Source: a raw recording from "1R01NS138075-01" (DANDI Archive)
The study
The depositors imaged calcium activity of neurons in the anterior cingulate cortex (ACC) of mice, and recorded behaviour, during five days of mirror exposure. They ask which circuit mechanisms underlie mirror-induced self-directed behaviour.

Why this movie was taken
It is one of many recordings across mice and sessions, and was not chosen for what it shows. It comes from a freely moving adult C57BL/6J mouse (mouse05), deposited session 2, about 35 min into a 53 min recording, filmed with a head-mounted Inscopix one-photon miniature microscope. GCaMP6f brightens as calcium rises in active neurons. Left: fluorescence at fixed contrast. Right: the same field, lightly smoothed, with diffuse background and each pixel's median over the clip subtracted, so steady signal is removed. Seven raw frames (about 20 per second) are averaged per movie frame, about 0.35 s apart, for 59.45 s; faster changes are blurred. No motion or bleaching correction was applied, so tissue shifts may also appear on the right. The scale is not recorded and the view may be rotated or mirrored. Mirror-facing times are not marked, and behaviour is not shown.

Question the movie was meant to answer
Where and when, if at all, does calcium-dependent fluorescence change in this ACC field during a mirror-exposure session?

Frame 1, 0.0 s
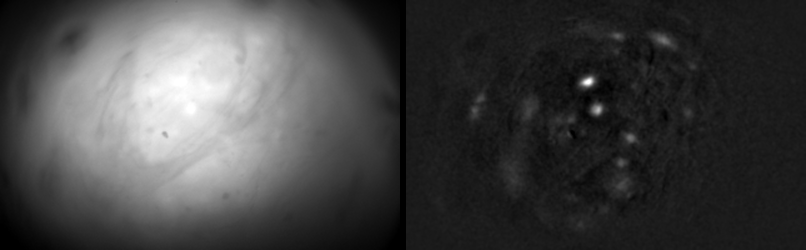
The anterior cingulate cortex of this mouse holds intermingled excitatory pyramidal cells and inhibitory interneurons that, in other work, help link attention, emotional value and the monitoring of one's own actions. When such a neuron fires, voltage-gated channels admit calcium, which binds GCaMP6f and brightens the cell; pumps and exchangers then clear the calcium, so the signal outlasts the spikes by a fraction of a second to seconds. The experiment asks which cells do this, and when, while the animal moves freely during a mirror session. Without behaviour shown, no event here can be tied to the mirror.

The network is sparsely active as the clip opens. Two compact, soma-sized neurons near the centre of the field already carry calcium well above their own clip median, so they probably fired just before or during this frame. Two weaker neurons and a few spots toward the periphery are modestly raised, either firing less or decaying from earlier bursts. Broader hazy patches probably come from out-of-focus cells or neuropil. Most of the tissue sits near its baseline, although the raw view glows throughout with resting indicator and scattered light, crossed by dark, probably vascular, streaks. A paired dark and bright edge beside a fixed dark speck warns that the tissue is slightly displaced.

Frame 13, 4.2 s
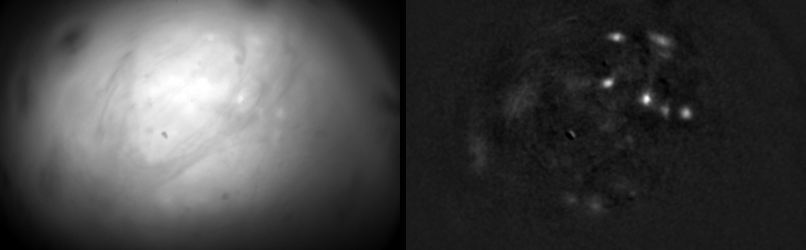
The active set of ACC neurons has largely turned over within about four seconds, as one group clears calcium and others take it up. Both central neurons return close to baseline, supporting the earlier idea that they had just fired. The lower one fades mostly by 1.4 s, but its upper neighbour lingers past 2.8 s, probably because it started with more calcium or kept spiking.

Meanwhile a neuron at the outer edge of the active cluster rises abruptly by 0.7 s, peaks at 1.0 to 1.4 s, decays, then brightens again at 4.2 s, consistent with a second burst. Two adjacent cells below the centre peak in the same second and fade by 2.8 s. A cell beside the outer neuron peaks around 3.5 s and is already falling. By 4.2 s two further neurons between it and the faded pair switch on sharply, and a peripheral cell that was already raised at the start rebounds.

These staggered transients suggest separately driven cells rather than one field-wide event. The dark speck's paired edges show continuing tissue displacement, but a shift this small beside a soma's width cannot readily explain isolated, soma-sized brightening without matching dark edges.

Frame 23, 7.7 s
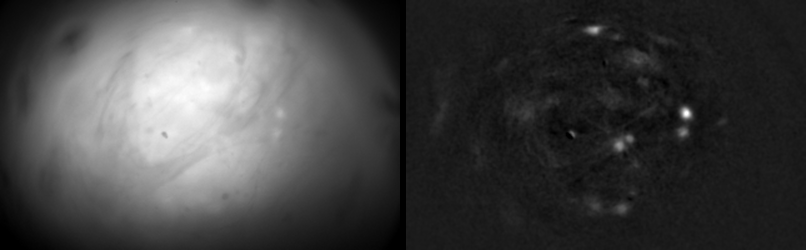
The ACC keeps handing activity from one small set of neurons to another, while one cell stays engaged throughout. The two neurons that switched on at 4.2 s lose about half their signal by 4.9 s and most of it by 5.9 s, so their firing was probably brief. The outer-edge neuron instead climbs further, dips until 6.3 s and brightens again by 6.6 to 7.0 s. Clearance alone would let it fade, so renewed spiking probably replenished its calcium.

Other cells join in turn. One on the opposite side of the centre rises by 4.9 s and then declines steadily; one below the cluster also rises by 4.9 s but surges again at 5.9 s before fading, consistent with a second burst. A further neuron builds from 6.6 to 7.0 s and is fading by 7.7 s, when its immediate neighbour, a cell beside the outer-edge neuron and another near the upper margin brighten. Closeness therefore does not guarantee simultaneous firing, though these late onsets could share an input.

Two hazy patches swell and fade more slowly, consistent with deeper cells or neuropil.

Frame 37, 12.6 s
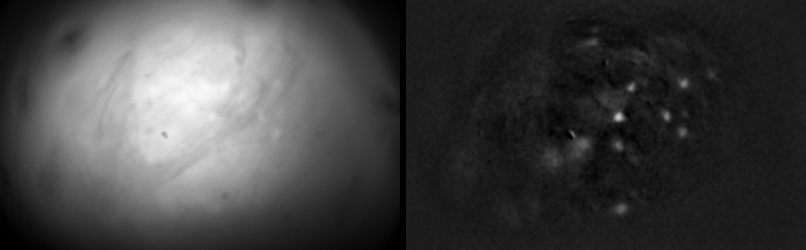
Activity in this ACC field passes through a cluster of neighbouring neurons before switching to another small set. The persistent outer-edge neuron finally falls quiet, fading smoothly from 7.7 s to near baseline by 10.8 s, so its spiking was probably no longer replacing the calcium being cleared.

The neuron below it and a cell nearer the centre rise together from 7.3 s, both peak at 8.4 s, dip at 9.1 to 9.4 s, then climb higher than before, the central one by 10.1 s and the other by 10.8 s. This parallel double rise makes shared input to the two plausible. The dip coincides with slight tissue displacement, but the edge neuron fades evenly through it and its inner neighbour switches on by 9.4 s, so a general loss of focus explains it poorly. That inner neighbour joins only for the second rise, which argues against a single drive to all.

A neuron below the cluster brightens by 11.2 s, peaks at 11.5 s and is already fading at 11.9 s, as the three later-active cells decline. By 12.6 s, three other compact cells have risen within about 0.7 s, though independent firing could also bring a few cells on together. Broad patches beside the dark speck brighten too, perhaps from deeper cells or neuropil, although displacement there makes this less certain.

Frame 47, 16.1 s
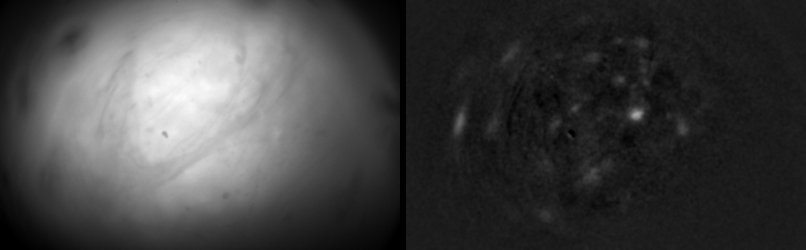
The ACC ensemble seen at 12.6 s winds down while activity passes to other cells. One neuron above the centre, only moderately raised before, surges by 13.3 s until it stands out even in the raw view, and two close neighbours rise with it, so shared input is plausible. Its signal stays high at 13.6 s but drops sharply by 14.3 s, consistent with a brief burst followed by calcium clearance; a dim remnant persists past 15 s.

The bright central cell fades steadily. A neuron right beside it rises weakly around 14.3 s, dims, then switches on strongly by 16.1 s, suggesting a second, larger burst, again staggered from its neighbour.

Hazy sources near the speck take separate turns: one peaks at 14.3 s, another below it around 15.0 to 15.4 s, probably deeper cells or neuropil. An elongated source at the opposite periphery brightens from 15.0 s and may be an active cell stretched by edge optics, although dark vessel-edge bands nearby show displacement and weaken that reading.

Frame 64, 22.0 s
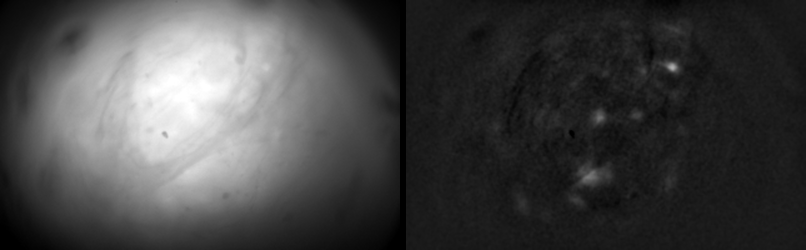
Several ACC neurons peak together near 18.2 s, then wind down at different rates before another set takes over. The central neuron that switched on at 16.1 s dips, then surges to its brightest at 18.2 s, implying renewed spiking. It dims gradually until 22.0 s, slower than a single brief GCaMP6f transient usually decays, so tapering firing probably kept supplying calcium. Its outer neighbour, already high at 17.1 s, fades almost completely by 21.0 s, and a cell above them flares only around 18.2 s. This overlap could reflect shared input acting on cells with different spike trains, or simply chance coincidence.

At the opposite periphery, the elongated source fades as a second one beside it rises and peaks at 18.2 s. The speck barely moves, so this handover favours two active sources over displacement.

By 22.0 s, a neuron near the upper margin is strongly active, bright enough to show in the raw view. A cell between the speck and the fading central neuron also rises, as does a hazy patch below, probably deeper cells or neuropil.

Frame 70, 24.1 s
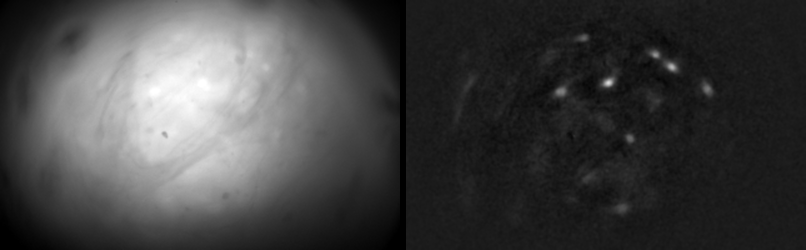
The ACC shifts from one dominant neuron to a scattered set of cells that take up calcium at nearly the same time. The upper-margin neuron keeps climbing to a peak around 22.7 to 23.1 s, then dims slowly, so it probably fired a sustained burst. Its immediate neighbour joins only at 23.4 s, a lag that argues against identical drive.

By 23.8 s, two cells above the centre and one at the outer edge switch on, and all three are brighter by 24.1 s, when further cells near the upper margin and lower periphery stand out. Shared input could bring separated cells on together, but a coincidence of a few cells is no larger than independent firing at these rates would give, so it does not by itself show an ensemble. The speck's imprint is weakening, so displacement is an unlikely explanation.

Two small cells near the centre flash at 22.4 s; one fades quickly, while the other decays by 23.4 s and rises again, consistent with a second burst. The cell beside the speck gains a close neighbour at 22.7 s before both decline, as the hazy patch below also wanes.

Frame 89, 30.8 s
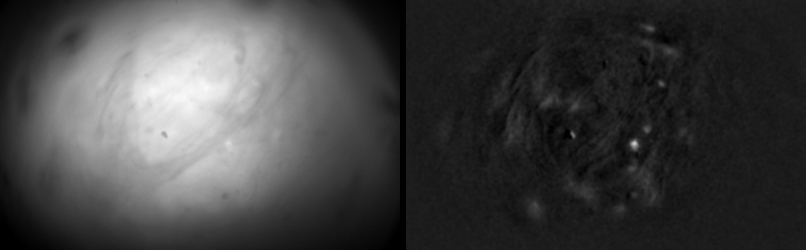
This set of ACC cells winds down unevenly, activity moves to neighbouring cells, and one neuron then briefly dominates a quieter field. The two cells above the centre dim by 25.2 s, while the upper-margin and lower-peripheral cells brighten until about 25.5 and 25.9 s and then decline, so their spiking probably outlasted that of the others.

By 26.2 s, a neuron immediately beside one fading cell surges, and a second source appears against the upper-margin cell. Both additions persist at 27.3 s as the speck's edges weaken, favouring separate neurons over displacement. More neighbours join by 28.0 s, but nearly all have dimmed by 28.7 s.

At 29.0 s a neuron below the centre, just under where the small central cell had faded, switches on, and by 29.4 s it stands out in the raw view. As it rises, thin faint lines fan out from its soma and are nearly gone by 30.1 s. They are probably its dendrites filling with calcium during an intense burst, although active neuropil could look similar. Its soma holds until 30.1 s and loses a third or more of its signal by 30.8 s, so strong firing probably stopped. Vessel edges and the speck reappear then, clouding the faint patches, but the shift is far smaller than the soma and hardly explains its drop.

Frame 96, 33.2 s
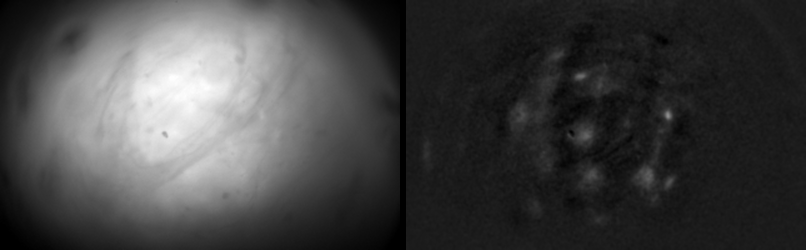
The ACC shifts from one strongly active neuron to a scattered set of weaker, broader sources. The dominant neuron keeps dimming, down to a faint remnant by 32.5 s. Because its decline continues while the speck's paired edges weaken, calcium clearance after firing stopped explains it better than displacement.

As that cell fades, a source below it brightens from 31.1 s and peaks at 31.5 s, alongside a lower-peripheral source. It falls by 32.2 s, when a compact cell just beyond it flashes, then partly recovers by 33.2 s, suggesting renewed firing. A hazy source below the speck rises and wanes between 32.2 and 32.9 s, while another right beside the speck builds over about a second and stays high. These slower, diffuse signals probably come from deeper cells or neuropil; their breadth is hard to explain by the speck's slight shift.

By 33.2 s, a cell above the centre and another near the outer edge stand out, the latter switching on within one frame. Activity has again spread to separate sources with staggered onsets.

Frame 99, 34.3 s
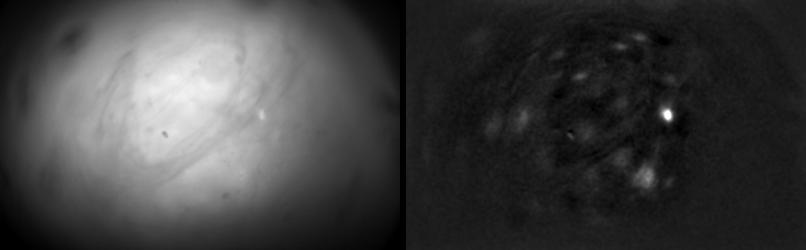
One ACC neuron near the outer edge now accumulates calcium faster than it can clear it, probably through sustained or accelerating spiking. The cell that switched on at 33.2 s brightens at each step and stands out in the raw view by 33.9 s. By 34.3 s it dominates the field. It lies where the outer-edge neuron's inner neighbour fired near 10 s, so it is probably that same cell recruited again. The speck's edges change little, so displacement cannot readily explain this compact, growing signal.

The hazy sources beside and below the speck fade, while the broad source in the lower field keeps brightening to 34.3 s. A compact cell next to it peaks at 33.6 s and then declines, as does a brief flash above the centre. A faint streak runs from the broad source toward the dominant neuron and weakens while both brighten, so it is hard to assign to either cell's dendrite; a vessel edge or neuropil is also possible.

Near the upper margin, one neuron rises by 33.6 s and its neighbour only by 34.3 s, when two sources on the opposite side also strengthen, again showing staggered recruitment.

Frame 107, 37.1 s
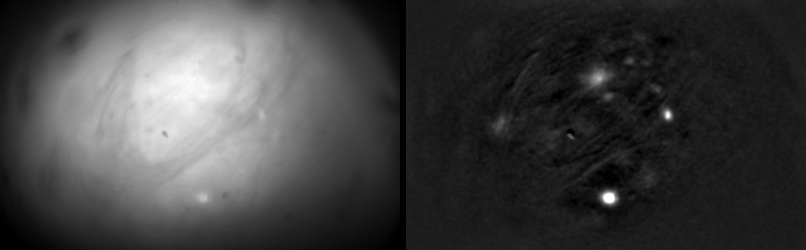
Dominance in this ACC field passes from the neuron near the outer edge to one at the lower periphery, with several seconds of overlap. The outer cell stays very bright through about 35.3 s, then shrinks and dims gradually to less than half by 37.1 s, so its firing probably tapered rather than stopped at once. The lower cell is barely raised at 34.6 s, clearly active by 35.3 s, holds level to 36.0 s, then surges by 36.7 s until it stands out in the raw view. This two-step rise suggests a modest burst followed by a stronger one before the first calcium had cleared.

A broader source above the centre builds steadily from 35.3 s, probably a deeper cell or neuropil, and a small cell just below it appears by 37.1 s. The broad lower source is already declining from its peak at 34.3 s, while its inner neighbour peaks later, at 35.0 s, and both are faint by 37.1 s. Strengthening vessel bands and speck edges show growing displacement, but the shift is only about a twentieth of a soma's width, so it hardly explains the lower cell's compact surge.

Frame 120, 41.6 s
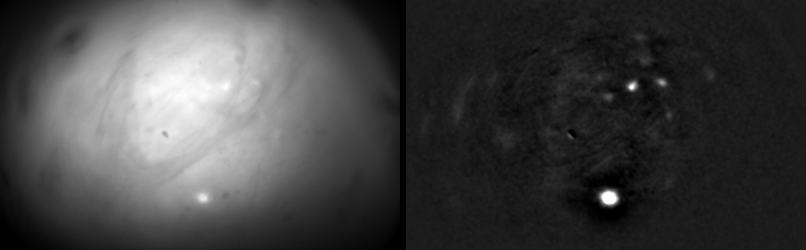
One ACC neuron keeps its calcium high for more than four seconds while smaller transients pass between other cells. The lower peripheral neuron stays intense throughout, but in the raw view its signal comes in waves: it dips slightly after 37.1 s, peaks at 38.8 s, falls by about a third to 40.2 s, then climbs to nearly twice its 37.1 s level by 41.6 s. Clearance alone would only lower it, so repeated bursts probably reload the cell before earlier calcium is gone. The dark surround is probably a product of background subtraction and is not evidence that its neighbours are inhibited.

The outer neuron continues its slow decline to a faint remnant, and the broad source above the centre also wanes. The small cell below that source peaks near 37.8 s, dims, partly recovers by 39.9 s and fades again, suggesting renewed firing. A neuron above the outer one switches on by 38.8 s and peaks around 39.9 s. As it decays, a more central cell, only faint at 40.9 s, surges by 41.3 s, at the spot that flared near 13.3 s, so probably the same neuron. Tissue displacement persists but stays far smaller than a soma, so it hardly explains these compact, staggered onsets.

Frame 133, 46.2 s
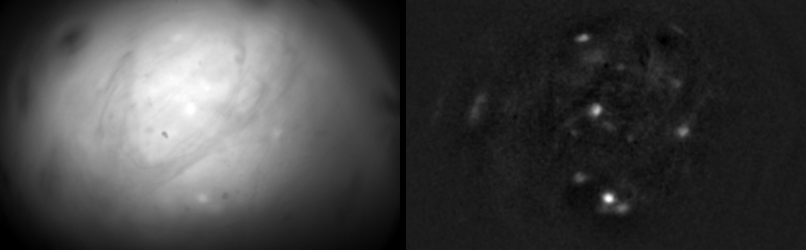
The long-active lower neuron finally winds down while the ACC recruits a new scattered set of cells. That neuron peaks near 42 s and then dims steadily, to half by about 44.8 s and under a third by 46.2 s, with no rebound, so its spiking probably tapers while calcium is cleared. Its dark surround fades in step, supporting the earlier view that subtraction, not inhibition, created it.

The cells above the centre fade by 44.1 s, as weaker central and outer neurons rise. A compact neighbour between them is clear by 44.8 s, when an upper-margin neuron also switches on and stays bright. By 45.8 s, separate cells beside the fading central and outer ones switch on together, and by 46.2 s both surge, the central one enough to show in the raw view. Their similar timing could reflect shared input or chance. Toward the speck from the lower neuron, a hazy source brightens at 43.4 s and again at 44.8 s and fades; a compact one lights up beside its position by 46.2 s, probably a different cell. Another emerges on the lower neuron's far side.

Because the speck's edges weaken meanwhile, displacement explains these compact onsets poorly.

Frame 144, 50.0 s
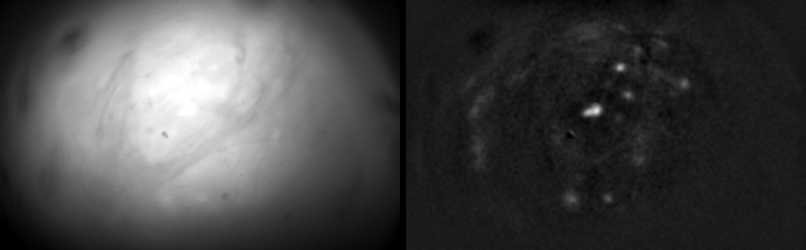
Two adjacent neurons at the centre of this ACC field now fire in overlapping turns, while the cells that dominated at 46.2 s clear their calcium. The central neuron peaks at 46.5 s and dims through 47.6 s, then a second source flares against its speck-facing side from 47.9 s, is brightest at 48.6 to 49.0 s and begins to fade after 49.3 s. The first cell rebrightens by 50.0 s, as strong as its neighbour or stronger, probably after renewed spiking. The two spots hold their positions as brightness passes between them, favouring two cells over displacement.

The lower neuron keeps fading, extending its slow wind-down, and the outer neuron falls quiet by 48.6 s. A hazy source beside the speck swells and wanes around 48.6 s. A cell above the pair flashes at 49.0 s and decays gradually, and one higher up, briefly raised at 47.6 s, returns by 50.0 s as a broader lower source emerges. Arcs at the far periphery are harder to assign, because edge optics stretch sources there and a small tissue displacement remains.

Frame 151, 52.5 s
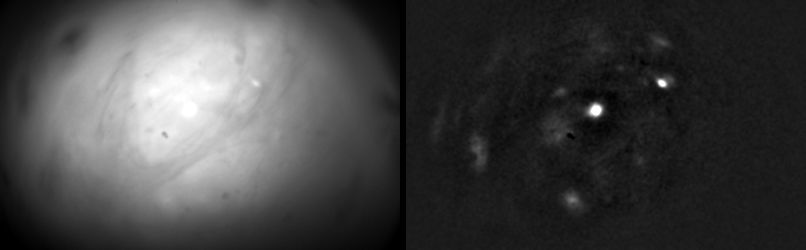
The ACC resolves the central pair's overlap in favour of one neuron, while a second neuron, nearer the outer edge, begins an intense burst. The central cell climbs through 50.7 s as its speck-facing partner dims, dips around 51.8 s, then reaches its brightest by 52.5 s. Clearance alone would not reverse that dip, so renewed spiking probably refilled its calcium.

The outer neuron is only faint at 51.1 s, yet by 51.8 s it shows in the raw view and stays high, with a dimmer source against its outer side. It lies where a neuron peaked near 40 s, so it is probably that cell active again. A cell farther out has already faded, so this is not that cell moving.

Other cells drop out: the two above the centre decline, and one on the speck's side rises at 50.7 s, peaks at 51.1 to 51.4 s and fades. Haze beside the speck builds from 51.8 s, probably deeper cells or neuropil. One far-peripheral source persists as the arcs around it change, favouring real activity there, since the tissue's remaining displacement is slight.

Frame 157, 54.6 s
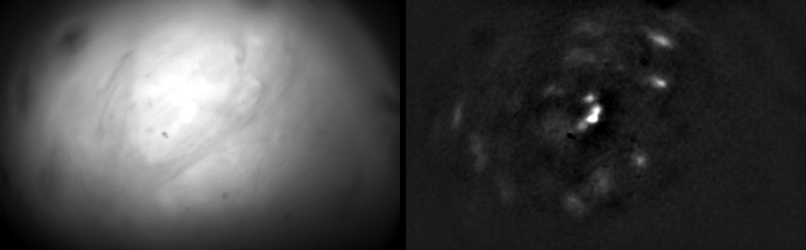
Activity in the ACC spreads stepwise through a tight central cluster as the neuron that dominated it clears its calcium. That neuron stays intense through 53.2 s, then shrinks. A source against its lower side emerges at 53.5 s, rivals it by 53.9 s and outshines it by 54.6 s. It sits most of a soma's width away from the speck-facing partner that fired near 48.6 s, whose own spot is now dim, so it is probably a third neuron. A smaller cell just above joins from 53.9 s, and a dimmer source toward the speck from 54.2 s. The speck's imprint hardly changes, so these additions are not one cell shifting. Their staggered onsets favour neighbouring neurons, possibly sharing input, although the dimmest could be a process of its bright neighbour.

The outer neuron dims steadily from 52.8 s, consistent with its intense burst ending, while the elongated upper-margin source builds to about 54.2 s. A compact cell in the lower field also switches on at 53.9 s, as the lower-peripheral source wanes, so recruitment reaches beyond the central cluster.

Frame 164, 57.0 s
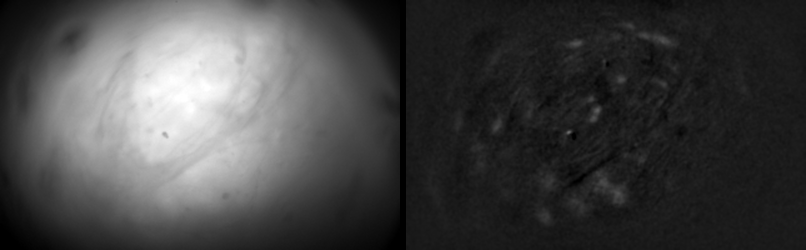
The ACC's central cluster winds down together after its stepwise recruitment, leaving a quieter field of weak, scattered sources. All its members dim from 54.9 s. The dimmest falls away first, and the neuron that outshone the rest loses its lead until only a faint pair remains at 57.0 s. This smooth decline fits calcium clearance after firing stopped or tapered. It begins before the tissue shifts direction at 55.6 s, when vessel bands strengthen, and that shift is too small beside a soma to account for the loss.

Activity does not end everywhere at once. A neuron above the speck flares at 54.9 s and is nearly gone by 56.0 s, consistent with a brief burst, while a source at the speck-side periphery peaks around 55.3 to 55.6 s. The outer, upper-margin and lower-field cells fade too. A compact cell between the cluster and the upper margin appears by 56.7 s. Lower hazy sources peak in turn and then spread sideways, perhaps as deeper cells or neuropil join, but the tissue shift makes this uncertain, as it does for the upper-margin arcs.

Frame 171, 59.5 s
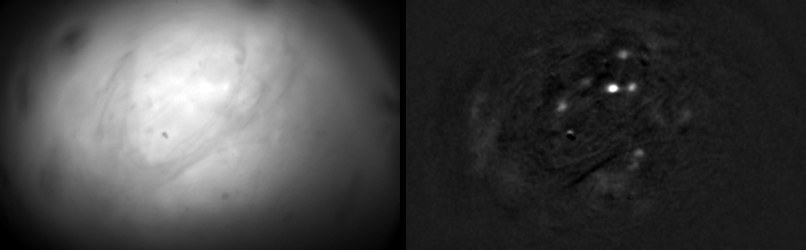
The ACC comes out of its brief lull by recruiting compact neurons one after another. As the old central pair fades below detection, a neuron between it and the upper margin rises at 57.7 s and grows intense by 58.1 s, enough to show in the raw view. It stays high at 58.8 s and then dims, consistent with a short burst followed by calcium clearance. Its place matches the neuron that flared near 13.3 and 41.6 s, so one cell has probably been recruited three times.

An upper-margin cell and a lower pair are active by 58.8 s. By 59.1 s a neighbour of the first neuron, on its speck-facing side, switches on, with a cell above the speck, and the neighbour dominates at 59.5 s as the lower pair wanes. The tissue shifts direction around then, judging by the speck's edges, but the two adjacent spots glow together in place, so they are separate neurons, perhaps sharing input. The peripheral haze at 59.5 s is less certain.

Across this minute, activity mostly passed between small, changing sets of cells; what drove it, mirror or otherwise, cannot be read here.

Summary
ACC neurons admit calcium when they spike. GCaMP6f reports that rise, then dims as pumps and exchangers clear the calcium, so brightness follows recent firing with a lag. In this minute, small sets of neurons, typically about five at once, took turns against a mostly quiet field. Two central cells were fading from the start, and an outer-edge cell fired repeatedly until about 10 s, when its inner neighbour joined. Several cells were active together near 12.6 and 18.2 s and again at 23.8–24.1 s.

Single neurons then dominated: one near 29.4 s, with faint dendrite-like lines around its soma, then the outer-edge cell's inner neighbour from 33.2 to about 36 s, and a lower-peripheral cell from 36.7 s, which peaked near 42 s and then tapered. Recruitment became scattered again by 46.2 s. Adjacent central neurons fired in overlapping turns at 48–52.5 s, and a third joined as their cluster widened stepwise to 54.6 s. After a lull near 57 s, two neighbouring neurons brightened in sequence by 59.5 s. Slower hazy signals probably came from deeper cells or neuropil.

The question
The movie answers the question partly. Calcium-dependent fluorescence clearly changes: compact, soma-sized sources rise and fall at different times, across the centre, upper, outer and lower parts of the field. The best evidence is at 0.0, 16.1, 34.3, 41.6, 50.0 and 59.5 s. The strongest cells at 34.3 and 41.6 s also show in the raw view, so subtraction did not create them. The tissue never shifts by more than about a tenth of a soma's width, too little to produce these compact transients.

Faint peripheral arcs and patches are less certain, because displacement and edge optics distort them. Continuously active cells could be hidden by median subtraction, onsets closer than 0.35 s cannot be ordered, and the brightest cells are clipped. Without mirror times or behaviour, no change can be linked to the mirror.

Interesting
1. Neurons differ in how long they hold calcium: the lower-peripheral cell stays high for about eight seconds (36.7–44.8 s), in successive waves, while others flash for a second or less. This could reflect cell type, firing mode or persistent input. The difference is clear, its cause unknown. Cell-type-specific GCaMP and simultaneous electrophysiology would test it.

2. Neighbouring neurons can fire in staggered turns (48.3–54.6 and 58.1–59.5 s), perhaps through local connections, which exist between ACC neurons in slices (PMC2770551), or shared input. I am confident of separate cells, but not of coupling: at most about six cells switch on within one second, no more than independent firing would give, and whether close cells correlate depends on how the diffuse background is removed. Longer recordings with source extraction, and single-cell optogenetic stimulation, would test this.

3. Several neurons appear to be recruited again after other sets have fired, at positions matching to within a fraction of a soma's width: one at 13.3, 41.6 and 58.4 s, one near 10.5 and 35 s, one near 40 and 52.5 s, and a central one at 0.0 and 50.0 s. Identity is likely, less so for the central cell in its crowded cluster. Tracking registered cells across the full 53 min, aligned to behaviour, would show whether they recur with particular actions.

